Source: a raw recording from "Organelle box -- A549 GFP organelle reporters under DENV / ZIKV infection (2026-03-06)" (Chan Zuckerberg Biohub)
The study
Live A549 human lung adenocarcinoma cells, each well carrying one GFP-tagged organelle marker, were imaged in 3D every 6 h on a spinning-disk confocal. The conditions were two uninfected wells, one Dengue-virus well and one Zika-virus well. The collection allows one marker to be compared across these conditions.

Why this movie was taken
It is one of 9 fields from Dengue well C5 with the ATP1B3 marker, and was not chosen for what it shows. Left: GFP-tagged ATP1B3, a plasma membrane marker, as a maximum projection that may not span the cells' whole depth (gamma 0.7; the brightest parts can saturate). Right: label-free phase of the same field, one plane, reconstructed from brightfield. There are 4 frames, at 0, 6, 12 and 18 h after the first; filming began a few hours after virus was added, dose not given. Scale 0.353 µm per pixel; fluorescence is reduced in size. No channel reports which cells are infected. Cells can move, divide or detach unseen between frames. Bleaching, drift and focus are uncorrected. Fields of one well may overlap and are not independent replicates.

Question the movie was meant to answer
Do the ATP1B3 signal and the shape, number and arrangement of the cells change over 18 h in a Dengue-exposed well, and does any change differ from that in uninfected wells?

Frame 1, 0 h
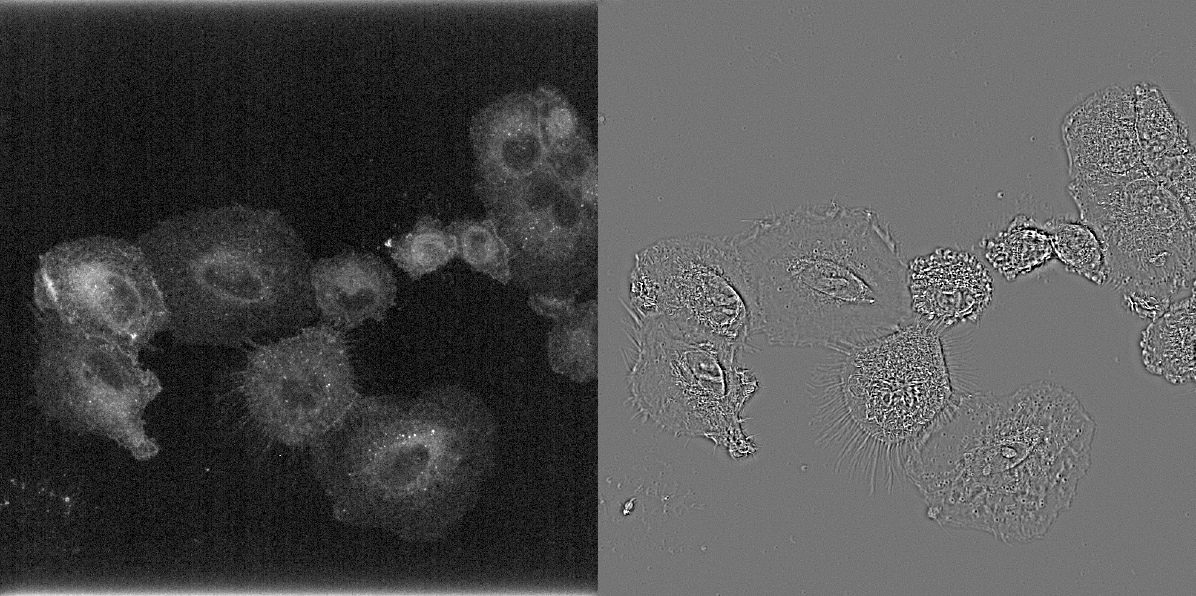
These A549 cells are lung epithelial cells carrying GFP on ATP1B3, the β3 subunit of the Na⁺/K⁺-ATPase. From other work, the β subunit is glycosylated, pairs with the catalytic α subunit in the ER, and escorts it through the Golgi to the plasma membrane, where the pump maintains ion gradients and volume. Dengue enters by endocytosis and replicates on remodelled ER, so infection could disturb the pump's delivery, recycling or abundance, as well as cell adhesion and survival.

About a dozen cells sit in small groups with much bare substrate, and all look attached. ATP1B3 spreads as a dim sheet over thin, flattened cells, as expected of surface membrane seen face-on, and brightens at some edges and contacts where membrane probably folds or overlaps. It also rings the dark nuclei, forms a haze beside one, and dots the cytoplasm, probably ER, Golgi and endosomal or lysosomal pools. Expression varies between cells.

One central cell is tethered by radiating fibres, suggesting its margin recently drew back, while two small adjoining cells may be recent daughters. Migration, division or stress could explain such shapes; none identifies infection. This is a few hours into exposure, a baseline for this field but not a pre-virus one.

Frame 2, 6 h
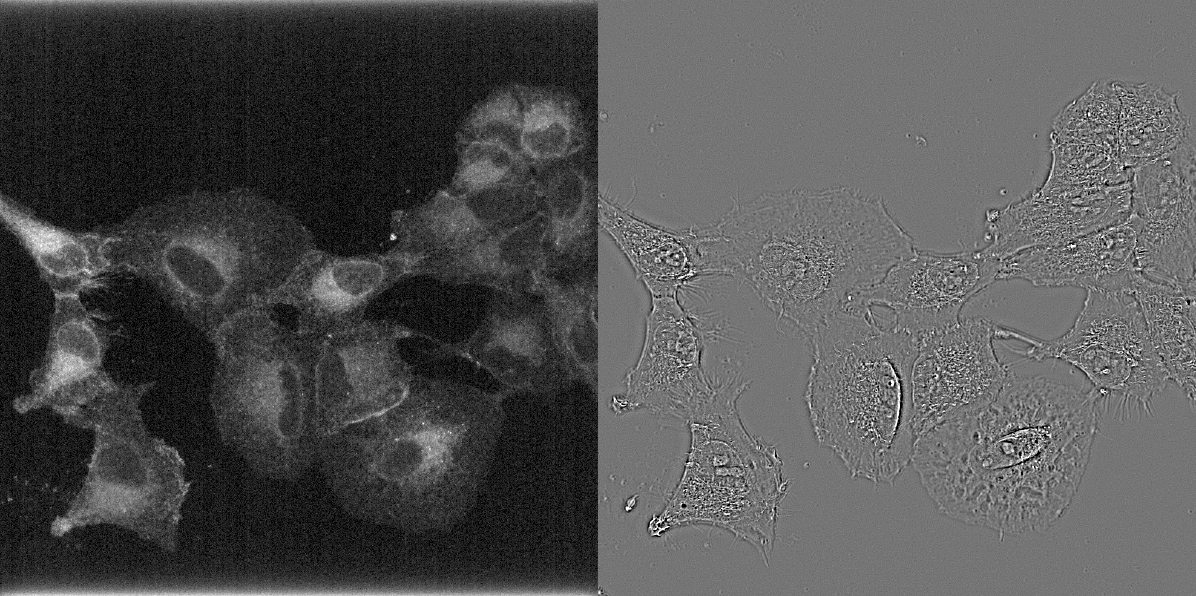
The cells have spread, moved and joined up, so the field now looks more like a connected epithelial network than separate islands. The small rounded cell and the two small cells beside it have flattened, bridging the large flat cell and the right-hand group. The left cells have narrowed into a chain, leaving retraction fibres where their margins drew back. Three cells stand where there were two, and two adjoin where the tethered cell was; division is plausible, especially if that cell was rounding for mitosis, but arrival of neighbours is also possible.

ATP1B3 now forms sharp lines at several contacts, where two apposed membranes are probably seen edge-on. In many cells it also makes a brighter haze on one side of a more clearly ringed nucleus, while scattered puncta are less obvious. More pump subunit is probably in the ER and Golgi, from new synthesis or slowed export, though cell thickness or focus could contribute. No cell is clearly dying, and none of this is specific to Dengue.

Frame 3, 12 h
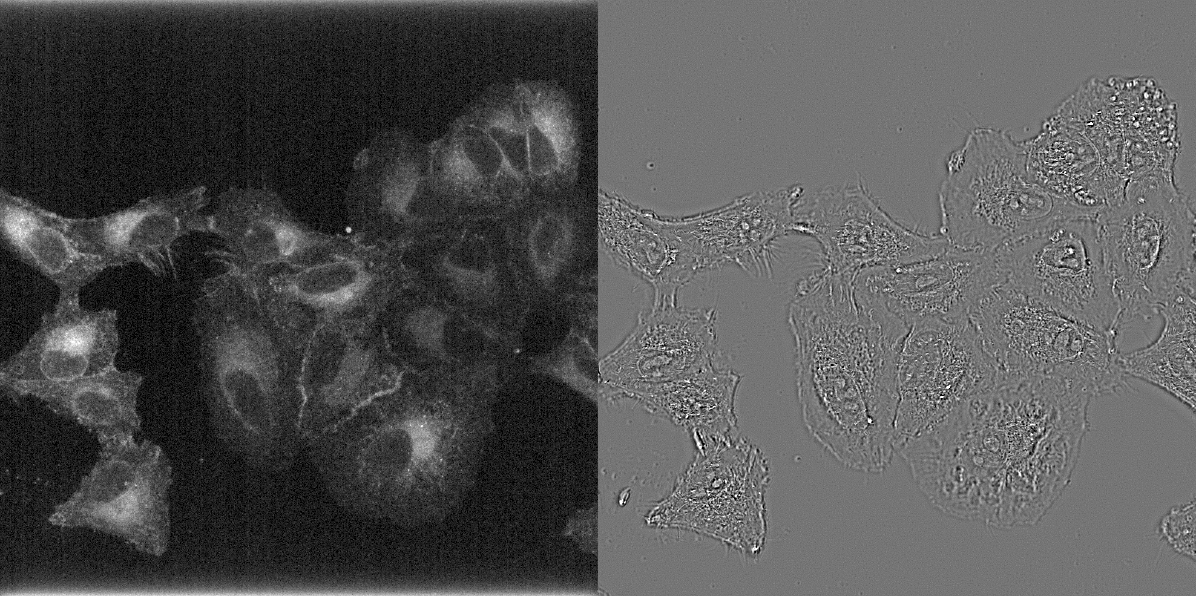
The epithelial network is being rearranged: the central and right-hand cells spread to close most of the gap between them, while a new split opens further left. Where one large flat cell lay, two smaller cells now stand, joined by a thin bridge and facing each other across retraction fibres. Their ATP1B3 hazes lie on opposite outer sides, so they are probably daughters of an unseen division moving apart, though the large cell may have shrunk as a neighbour arrived. The left-hand one now joins the left chain and the other the centre; the chain itself has not pulled away from the central cells. The chain's column has an extra cell, and another cell has reached the field's lower right corner, so migration adds cells too.

Central contacts carry longer, more jagged ATP1B3 lines, so junctions are probably maturing or under tension. The perinuclear haze persists, and in the large lower cell it is brighter and more compact with bright puncta, probably Golgi and endosomal pools. Coarse round granules, possibly lipid droplets or vacuoles, have appeared toward the outer edge of the upper right cells. Stress could cause this, as could infection, but it is not specific to Dengue. No cell is clearly dying.

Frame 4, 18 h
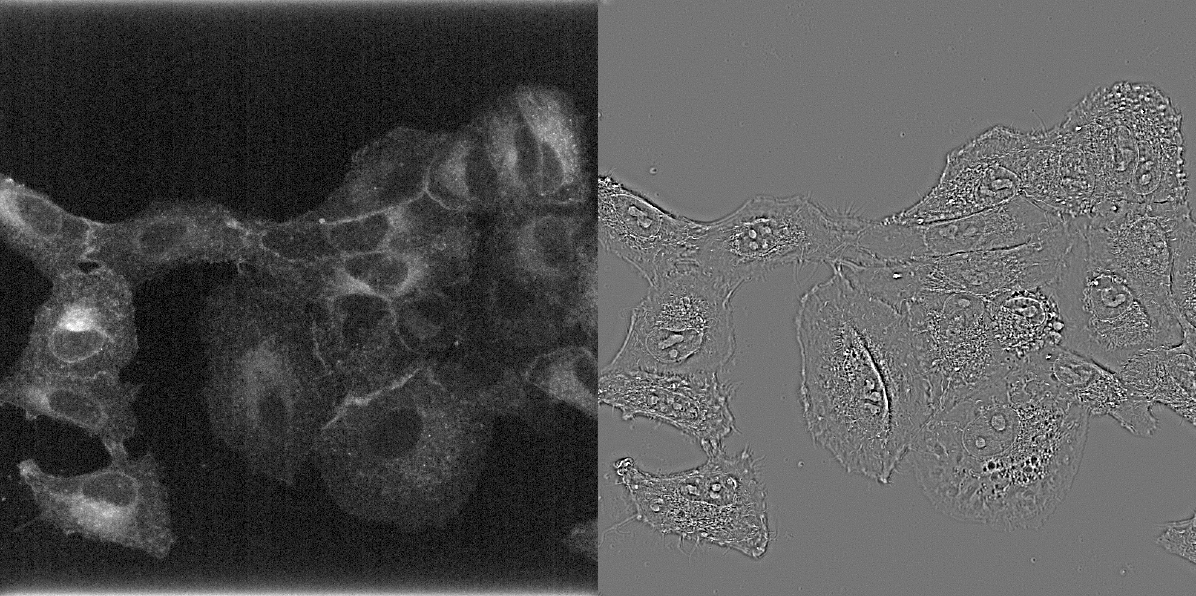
The epithelial network is knitting tighter at its centre while still stretching at the lower left. The two cells that faced each other across retraction fibres have re-spread and rejoined, so their parting at 12 h was temporary. ATP1B3 marks new contacts there and outlines a cluster of closely packed central cells. The lowest left cell has drawn back, leaving a narrow bridge.

The cells now differ sharply in their inner ATP1B3 pool. The perinuclear haze has dropped to less than half in the bridging cell and to about a third in the large lower cell, whose thin margins kept their signal, yet it has brightened into a compact body beside one nucleus in the left column. Bleaching alone cannot do both, so pump subunit has probably left or dispersed from the Golgi region in some cells, though focus or projection depth may contribute. The large lower cell has gained coarse dark granules, perhaps lipid droplets or vacuoles, and those in the upper right persist along the outer edge. One central cell is compact and granular, probably stressed or rounding; death is unconfirmed, and shrunken cells occur in uninfected fields too. Compact juxtanuclear bodies are commoner in two neighbouring Dengue fields than in three uninfected ones at this time, so the left-column cell is a candidate for infection, but unproven.

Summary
ATP1B3 pairs with the Na⁺/K⁺-ATPase α subunit in the ER, passes through the Golgi and reaches the plasma membrane, where the pump maintains ion gradients. At 0 h, about 14 A549 cells sat in small groups, with ATP1B3 dim over flat cells, around nuclei and in cytoplasmic puncta. By 6 h the cells had spread and joined, ATP1B3 lined several contacts, and many cells had a one-sided perinuclear haze, probably ER and Golgi. By 12 h the central contact lines were longer and more jagged, and two cells, probably daughters, stood parted where one large flat cell had been. By 18 h that gap had closed and central cells were packed more tightly. The haze had faded in the bridging and large lower cells, the latter gaining dark granules, but had become a bright compact body in one left-column cell. About 20 cells were then present, through probable division and some arrival. Most stayed spread and attached.

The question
The movie answers this partly. Within this field, ATP1B3 shifted from diffuse and punctate (0 h) to perinuclear haze and contact lines (6 and 12 h), then lost haze in some cells while contacts persisted (18 h). Cells spread, increased in number and formed a more connected network, with temporary separation at 12 h. There was no widespread rounding, detachment or obvious death; one compact, granular cell at 18 h is ambiguous. In three uninfected fields cells likewise covered more ground, lined their contacts with ATP1B3 and lost puncta between 0 and 6 h, and a few cells shrank, so these changes need no virus. One possible difference is that compact, bright juxtanuclear ATP1B3 bodies were common by 18 h in two other Dengue fields (36 and 21 bright bodies by one threshold, against 13 to 15 in uninfected fields), where the haze mostly stayed broad. This field shows only a little of that. All Dengue fields come from one well, cell densities differ, infected cells are unmarked and there is no pre-virus frame, so a Dengue effect is suggested, not shown.

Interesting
First, compact juxtanuclear ATP1B3 bodies may mark infected cells. Flaviviruses, including Dengue, gather host ER into perinuclear replication compartments [PMC10754076], and ER signal rises near the nucleus in Dengue-infected live cells [PMC9640912], so newly made ATP1B3 could be concentrated there; a compacted Golgi is the alternative. I am fairly sure the bodies are commoner in the Dengue fields seen, but not of their identity. Staining for dsRNA or NS3, an ER marker and a Golgi marker in the same cells would decide.

Second, the large lower cell lost its compact haze between 12 and 18 h as granules accumulated, while its margins stayed equally bright. The Golgi may have dispersed, or cargo may have left it while lipid droplets or vacuoles formed; a changed projection depth is also possible. I am moderately sure of the coincidence, but not of a link. Golgi, lipid and lysosome dyes in full 3D stacks, imaged every few minutes, would test it.

Third, ATP1B3 lines some contacts strongly and others weakly (6–18 h), as in uninfected fields. This could reflect junction maturity, selective retention (β subunits of neighbouring cells can bind each other, PMC8192048), or simply membrane overlap and cell height. I am fairly sure of the unevenness, but not its cause. Full 3D stacks with E-cadherin and a general membrane dye would separate these.

